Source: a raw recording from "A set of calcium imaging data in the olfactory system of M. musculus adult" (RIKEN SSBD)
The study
In vivo two-photon GCaMP imaging of the adult mouse olfactory system, from sensory neurons to mitral/tufted (M/T) cells, comparing activity during nasal airflow (natural breathing, artificial sniffing or continuous flow) and during odors at several dilutions.

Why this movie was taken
It is one of many odor recordings; the file label suggests field of view 2, trial 9 (inferred). The mouse is living and tracheotomized, with artificial sniffing at one cycle per 0.6 s (inferred). GCaMP3 reports calcium in M/T cells, probably their dendrites in glomeruli (inferred). Odor: guaiacol 1:1000 (inferred from the label), for 12 s; onset at about 55 s is inferred, not recorded. Both panels show the same 445 x 24 µm strip, 0.66 µm per pixel. Top: gray fluorescence, lightly smoothed. Bottom: dF/F against the 48-53 s mean, 4 µm blur; black no change, red +30%, yellow +80%, white +150% or more, blue -25%, cyan -50%. 262 frames, 0.107 s apart, each the mean of 3 scans, cover 48.0-75.9 s of an 81 s recording. The detector offset is not subtracted, and motion and bleaching are not corrected. No structures are labelled.

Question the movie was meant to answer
Does M/T cell calcium change around the odor exposure, where along the strip and when, and is there any fluctuation with the sniff cycle?

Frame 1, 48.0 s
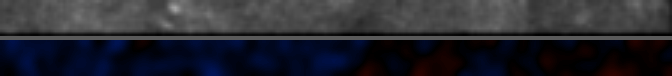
The strip crosses the surface of a living mouse's olfactory bulb, where mitral and tufted (M/T) cells probably spread their apical dendrites into glomeruli. There, axons of sensory neurons sharing one odorant receptor release glutamate onto M/T tufts, while periglomerular and short-axon cells restrain both sides of the synapse. When M/T cells depolarize, calcium enters their dendrites and GCaMP3 brightens. Because the mouse breathes through a tracheal tube, artificial sniffs set nasal airflow, and sensory neurons, known from other work to respond to airflow itself, can drive the bulb even without odor. Guaiacol will test which glomerular territories are excited or suppressed, and whether the 0.6 s sniff rhythm shows in their calcium.

About 7 s before the inferred odor onset, the M/T cells are at rest. GCaMP3 fluorescence is dim and nearly even, as expected of densely packed dendrites, with a few small bright spots that may be cell bodies or dendritic pieces. Calcium signal sits slightly below the baseline mean through the half containing those spots, and is mixed, with faint rises, in the other half. This could be a trough between sniffs, slow spontaneous activity or noise; one frame cannot separate them.

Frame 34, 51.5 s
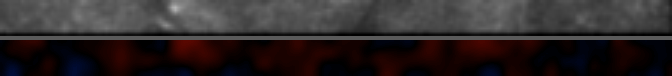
The M/T cells are already pulsing with the sniff cycle, although no odor response has begun. In the middle and under the brighter band, GCaMP3 signal rises and falls about every 0.60 s, making six pulses by 51.5 s that swing between roughly -10% and +5-13% around baseline. Sniffed air alone probably excites sensory neurons at each inhalation, which then drive M/T tufts. In other mice, sensory neurons and M/T cells follow breathing without odor, probably in part because sensory neurons sense airflow mechanically (PMC7378796).

The pulses occur almost together along the strip but differ in strength. They are largest in the middle and the brighter band, about half as large at the end beyond the bright bodies, and only a few percent just beyond the dark gap and at the far end. Brain movement should not respect such borders, and sideways shifts stay far below a cell's width, so airflow-driven calcium is the better reading; small depth movement cannot be excluded. The first frame's difference between the halves did not persist.

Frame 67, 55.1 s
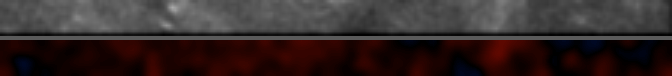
The M/T cells keep their airflow rhythm, and no odor response has emerged. GCaMP3 signal peaks near 52.0, 52.6, 53.2, 53.8, 54.4 and 55.0 s, one pulse per 0.6 s, with middle and brighter-band peaks of about +5-10% and troughs near -10%. The unchanged size and spacing show that sensory neurons are being driven at a steady pace. The 54.4 and 55.0 s rises are two more of these pulses, so neither signals guaiacol.

Between about 53.2 and 53.8 s, dendrites at the end beyond the bright bodies stay raised while the middle dips to about -10%, so a shared airflow drive cannot explain everything. A brief local input or weaker inhibition there could add to it, and so could slight tissue movement. The far end and the cells just beyond the dark gap still pulse least, probably because airflow drives their inputs weakly.

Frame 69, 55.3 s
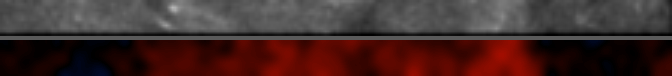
The M/T cells across the middle of the strip may be starting to respond to guaiacol, though one raised frame is not yet proof. Their calcium is near baseline at 55.2 s. About 0.1 s later GCaMP3 signal is up by about 10-15% from beside the small bright bodies through the brighter band. This is only slightly above earlier pulse peaks, but it comes at the wrong time for them: the airflow rhythm so far would put the middle at a trough near -9%.

The raised stretch, about 260 µm, is wide enough for several mouse glomeruli, so probably more than one receptor's input is involved. It ends abruptly at the brighter band's outer edge, which may be a glomerular border. Both ends stay near baseline, arguing against whole-strip brain movement.

The timing suits a new inhalation carrying odor to sensory neurons, which would excite M/T tufts sooner and harder than air alone. A mistimed airflow pulse or spontaneous burst could look the same; a response that persists or grows over the next sniffs would favor guaiacol.

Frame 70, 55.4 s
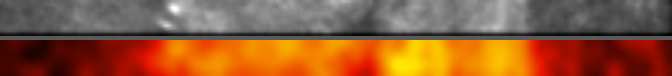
The M/T cells are now strongly excited across the middle of the strip, and guaiacol reaching the sensory neurons is the likeliest cause. In about 0.1 s their GCaMP3 signal climbs from roughly +10-15% to about +50-75%, well beyond any earlier airflow pulse. Because GCaMP3 is a fairly slow indicator, so steep a rise suggests many cells firing together, as when one inhalation delivers odor to many sensory neurons and glutamate arrives in a volley. The bright bodies stay in place while their surroundings brighten, so movement is a poor explanation.

The response is strongest just beyond a darker gap and weaker within it, so the gap may separate two glomerular territories, or be a vessel with few dendrites. The sharp outer edge of the brighter band persists, supporting a border there. Both ends now rise weakly, perhaps from weaker inputs or out-of-focus light. Whether this larger calcium signal also falls between sniffs, as the airflow pulses did, remains to be seen.

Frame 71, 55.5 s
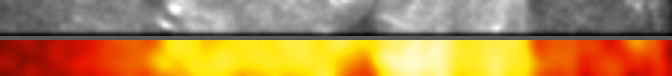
The M/T cells are still being driven harder, and the excitation now involves nearly the whole strip. Their GCaMP3 signal reaches about +85-95% across the middle and brighter band and roughly +125% just beyond the dark gap, so calcium is still entering faster than it is cleared. The cells beyond the gap had almost no airflow pulse yet respond most, so airflow sensitivity did not predict guaiacol sensitivity. The gap lags and stays dark in raw fluorescence while its borders brighten, which favors a vessel or a dendrite-poor boundary.

The far end, beyond the brighter band, climbs from about +15-20% to +30-50%. It gains proportionally more than the middle, so out-of-focus light, which should stay a fairly fixed fraction, probably cannot explain it all. Its M/T cells may receive weaker or slower guaiacol input, or lateral excitation. The opposite end rises least, grading upward toward the bright bodies.

The climb has lasted only about 0.3 s, half a sniff, so pulsing of the odor response itself cannot yet be judged.

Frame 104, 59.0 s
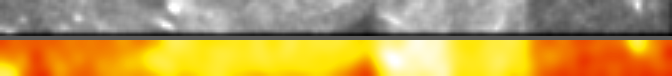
The M/T cells answer guaiacol with one large calcium pulse per sniff, riding on a sustained rise. Across the middle, GCaMP3 signal peaks at about +115% near 56.1 s and again every 0.6 s, easing to about +92% by 59.1 s, with troughs falling from +73% to +57%. Just beyond the dark gap the pulses exceed +150% until about 58 s. Compared with the earlier airflow pulses, the middle's peaks come roughly 0.07-0.09 s earlier in the cycle; odor also advances firing phase in mitral cells in other work (PMC7378796).

The slow decline probably reflects adaptation of sensory neurons, which accounted for most glomerular habituation after 30 s of odor in other mice (PMC4585128), but presynaptic or periglomerular inhibition could add to it. The far end declines too, from pulses near +79% to +55%.

The opposite end starts with the rest but builds over five sniffs, from +43% at 55.7 s to +79% at 58.0 s, and its pulses peak about 0.15 s after the middle's. There a small body, perhaps a soma or dendrite, brightens by 56.7 s and stays so. Slower input, or inhibition early in each sniff, could explain this.

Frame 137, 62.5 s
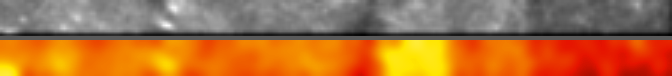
The M/T cells keep pulsing with every sniff while guaiacol should still be flowing, and the sustained part of their excitation sinks at different rates in different territories. Across the middle, GCaMP3 pulse peaks ease from about +92% to +79%, with troughs going from about +50% to +40%; each swing stays near 40 points, so every inhalation still renews sensory input. The far end's pulses shrink from about +55% to +46%. The cells just beyond the dark gap decline from peaks near +146% to +126% yet remain the most active, and sharp edges set them apart over about 50 µm, plausibly one glomerulus or part of one.

The opposite end holds a cycle average near +60-65%, so by about 62 s it roughly equals the middle. Bleaching or fading odor supply alone would not easily spare it. More likely, strongly driven inputs adapt or are inhibited more, while weaker inputs persist; receptor adaptation and local inhibition both fit. Its pulses still trail the middle's, so it is often highest while the middle is falling.

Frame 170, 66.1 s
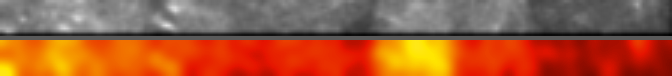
The M/T cells still fire a calcium pulse with each sniff, while slow adaptation continues in most territories but not in all. Across the middle, GCaMP3 signal swings between about +75% and +35-40%, and its peaks hardly fall, from +76% to +73%. The cells beyond the dark gap ease from peaks of about +126% to +112-115% at 65.7-65.9 s, and the far end from +43% to +39%, except around one small body, perhaps a soma or dendrite, that stays about 10 points brighter.

The end beyond the bright bodies instead edges upward. Its cycle average grows from about +64% to +70%, with peaks of +79-86% between 63.5 and 64.7 s, so it now exceeds the middle. Inputs that adapt less, or slowly fading inhibition, could do this; neither is shown directly.

That end peaks nearly 0.2 s after the middle, a third of a sniff. Moments when one territory falls as the other rises, as around 64.0-64.3 s, are therefore mostly a phase difference within each sniff. A step beside the bright bodies, where both slow trend and phase change, suggests another glomerular border.

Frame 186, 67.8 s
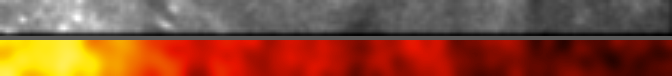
The M/T cells lose their guaiacol drive after the inhalation that peaks near 66.9 s. Just beyond the dark gap, GCaMP3 signal reaches about +108% at 66.4 and 66.9 s, but the pulse expected near 67.5 s never comes. Calcium instead decays smoothly to about +50% at 67.5 s and +24% at 67.8 s, with a time constant near 0.5 s, as expected if input stops and cells clear calcium while GCaMP3 unbinds it. The far end sinks with it to about +10%. This fits odor ending at the inferred 67 s.

The middle pulses to about +73% and +70%, then still reaches +54% at 67.5 s, which may reflect airflow or residual odor. Under the brighter band that pulse is much weaker, about +32%, before calcium falls to +16% at 67.8 s.

The end beyond the bright bodies does not fall. It climbs to its highest level, about +93% at 67.1 s, and is still +87% at 67.8 s, peaking while the middle is falling or low, as in earlier sniffs. Slowly ending input or release from inhibition could explain this.

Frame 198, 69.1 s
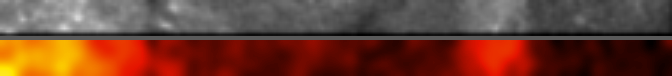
The M/T cells enter a post-odor state that differs between territories: most lose excitation, but those under the brighter band become active again. Their GCaMP3 signal is down to about +9% at 68.0 s, pulses to about +45-50% at 68.2 s, falls to +20% at 68.5 s, and reaches about +62% at 68.8 s, growing from sniff to sniff. This stretch, about 50 µm wide, plausibly belongs to one glomerulus. Its neighbors toward the dark gap stay below +20% and the far end near +10%, so a shared brain movement is unlikely.

If guaiacol ended near 67 s, this is probably an off-response: release from lateral inhibition, or airflow input that odor had masked. Glomeruli of M/T dendrites whose after-odor activity runs opposite to their odor response are known from other mice (PMC13066794), though these cells had also responded to odor. Lingering odor favoring one receptor is also possible.

The middle pulses with the band, to just under +40% at 68.2 and 68.7 s, one sniff apart, then falls to +13%. The end beyond the bright bodies decays slowly, from about +87% to +65%, with small peaks at 67.8, 68.4 and 69.0 s, just when the middle is lowest. The two now follow nearly opposite sniff phases.

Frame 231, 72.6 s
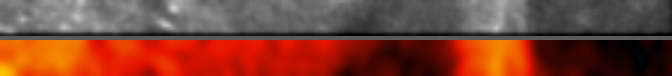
The M/T cells in the middle and under the brighter band now pulse steadily with the sniffs, while the strongest guaiacol responders stay quiet. In the middle, GCaMP3 signal reaches about +40-46% and falls to +11-17% in every 0.6 s cycle from 69.4 to 72.4 s. The band pulses with it, between about +30% and +66-69%. Both swing further than the airflow pulses before odor, about 28 points against 17 in the middle and 36 against 19 in the band.

Just beyond the dark gap, cells pulse by only about 7 points around +10%, much as before odor, reinforcing a territorial border. Residual odor is therefore a weak explanation, because it should favor these strong responders. Airflow input amplified after odor, through fading inhibition for example, fits better. In the band, troughs that stay near +30% suggest a tonic drive or incomplete calcium clearance.

The end beyond the bright bodies decays from about +65% to +40-50%, with small peaks near 69.7, 70.3, 70.9 and 71.5 s, each close to a trough in the middle. Its cells probably receive late excitation or early inhibition in each sniff.

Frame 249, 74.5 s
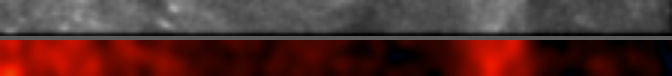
The M/T cells across the middle and under the brighter band keep pulsing with each sniff well after the inferred odor end, and the pulses are beginning to weaken. In the middle, GCaMP3 signal peaks near 73.0, 73.5 and 74.2 s at about +40%, +39% and +32%, with troughs falling from +15% to +7%. The band pulses in step, with peaks of about +57-59% and troughs sinking from +32% to +23%. This fits each sniff renewing sensory input, followed by partial calcium clearance.

The pulses fade toward the dark gap, and the former strong responders and far end stay near baseline, so shared movement is unlikely. They still exceed the pre-odor airflow pulses, suggesting enhanced airflow responses, reduced inhibition or residual odor; a slow decline would fit any of these wearing off.

The end beyond the bright bodies decays from about +50% to +20-25%. It shows small peaks near 73.9 and 74.4-74.5 s, when the middle is low, again fitting a nearly opposite phase.

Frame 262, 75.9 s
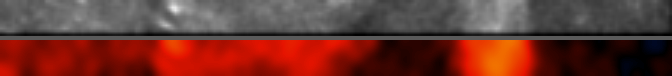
The M/T cells in the middle and under the brighter band keep following the sniffs to the end of the movie, about 9 s after the inferred odor end. In the middle, GCaMP3 signal jumps from about +7% to +32% between 74.5 and 74.8 s, is down to +22% at 75.0 s and +10% by 75.2 s. It reaches +30% at 75.4 s, falls to +5% at 75.7 s and is raised again at 75.9 s, fitting a 0.6 s cycle. A quick rise and slower fall suit a brief sensory volley followed by calcium clearance.

The band swings nearly in step, between about +23% and +55%, but never reaches baseline. Its cells probably keep some tonic drive or clear calcium incompletely. The former strong responders pulse only between about +2% and +8% and the far end stays near baseline, so activity after odor does not simply mirror guaiacol sensitivity.

The end beyond the bright bodies settles near +15-25%. Its small peaks, at 75.0-75.1 and 75.7 s, come as the middle falls or is lowest, and it is lowest at 75.3-75.4 s when the middle peaks, so its nearly opposite phase persists.

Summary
In the olfactory bulb, airflow and odor excite sensory neurons, whose axons drive mitral/tufted (M/T) dendrites within glomeruli while local interneurons restrain both. M/T depolarization admits calcium, which brightens GCaMP3. Before odor, the M/T cells already pulsed every 0.60 s, by about 17-19 points of dF/F in the middle and brighter band and far less elsewhere. From 55.3 s, when that rhythm should have been at a trough, calcium climbed steeply, peaking near 56.1-56.8 s at about +115% in the middle and above +150% just beyond the dark gap. That onset suits guaiacol arriving with an inhalation.

Every sniff then gave a pulse of about 40 points on a slowly sinking plateau, probably through receptor adaptation or inhibition. The end beyond the bright bodies built up more slowly, kept its level, and reached +93% near 67.1 s. After the 66.9 s pulse, the strongest responders missed the next one and fell to +24% by 67.8 s, close to the inferred odor end. From 68.2 s the cells under the brighter band became active again and, with the middle, pulsed more strongly than before odor until 75.9 s, weakening late. The slow-building end decayed to about +15-25%.

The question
The movie answers it. M/T calcium clearly rises near the inferred odor onset (55.3-55.5 s) along nearly the whole strip, strongest just beyond the dark gap, more slowly at one end, and by less at the far end. Three repeat guaiacol trials of this field show the same pattern. Attributing it to guaiacol is likely but unproven, because odor timing was not recorded and no blank was available. The strongest responders and far end return to within a few percent of baseline, so bleaching is small; the uncorrected detector offset makes percentages approximate.

Calcium fluctuates at the sniff period throughout, before, during and after odor (period 0.60 s in each epoch). Sniff timing is itself inferred, so locking to the sniff is probable rather than measured. Movement is a poor explanation, because pulse size and phase change at territorial borders.

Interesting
1. Cells under the brighter band reactivate after the inferred odor end (from 68.2 s), and their sniff pulses are about twice their pre-odor size, while the strongest responders return to weak airflow pulses. This could be release from inhibition, amplified airflow drive or lingering odor; off-responses that run opposite to the odor response are known in mouse M/T dendrites (PMC13066794). The pattern is clear and repeats; the cause is uncertain. Test: repeat with blanks, a photoionization detector, airflow on and off, and local GABA receptor block.

2. Guaiacol shifts sniff phase, and differently by territory. In the middle, pulses come about 0.07-0.09 s earlier during odor. At the slow-building end, pulses run with the middle before odor, trail it by about 0.15-0.19 s during odor, and are nearly opposite after it. I am fairly sure of the shifts, which recur in all four trials, and unsure of the mechanism; mitral and tufted cells are known to lock differently to sniffs, with odor advancing mitral firing (PMC7378796). Test: record sniff pressure and change sniff rate while imaging identified mitral and tufted cells; a fixed delay would shift phase with rate.

3. Airflow and odor sensitivity are separable. The cells just beyond the dark gap pulse by only about 6 points with air yet respond most to guaiacol, whereas the middle and brighter band follow air well. Receptor type probably sets both. I am confident of the difference and unsure of its origin. Test: image sensory axons and M/T cells together while varying flow rate and guaiacol concentration.

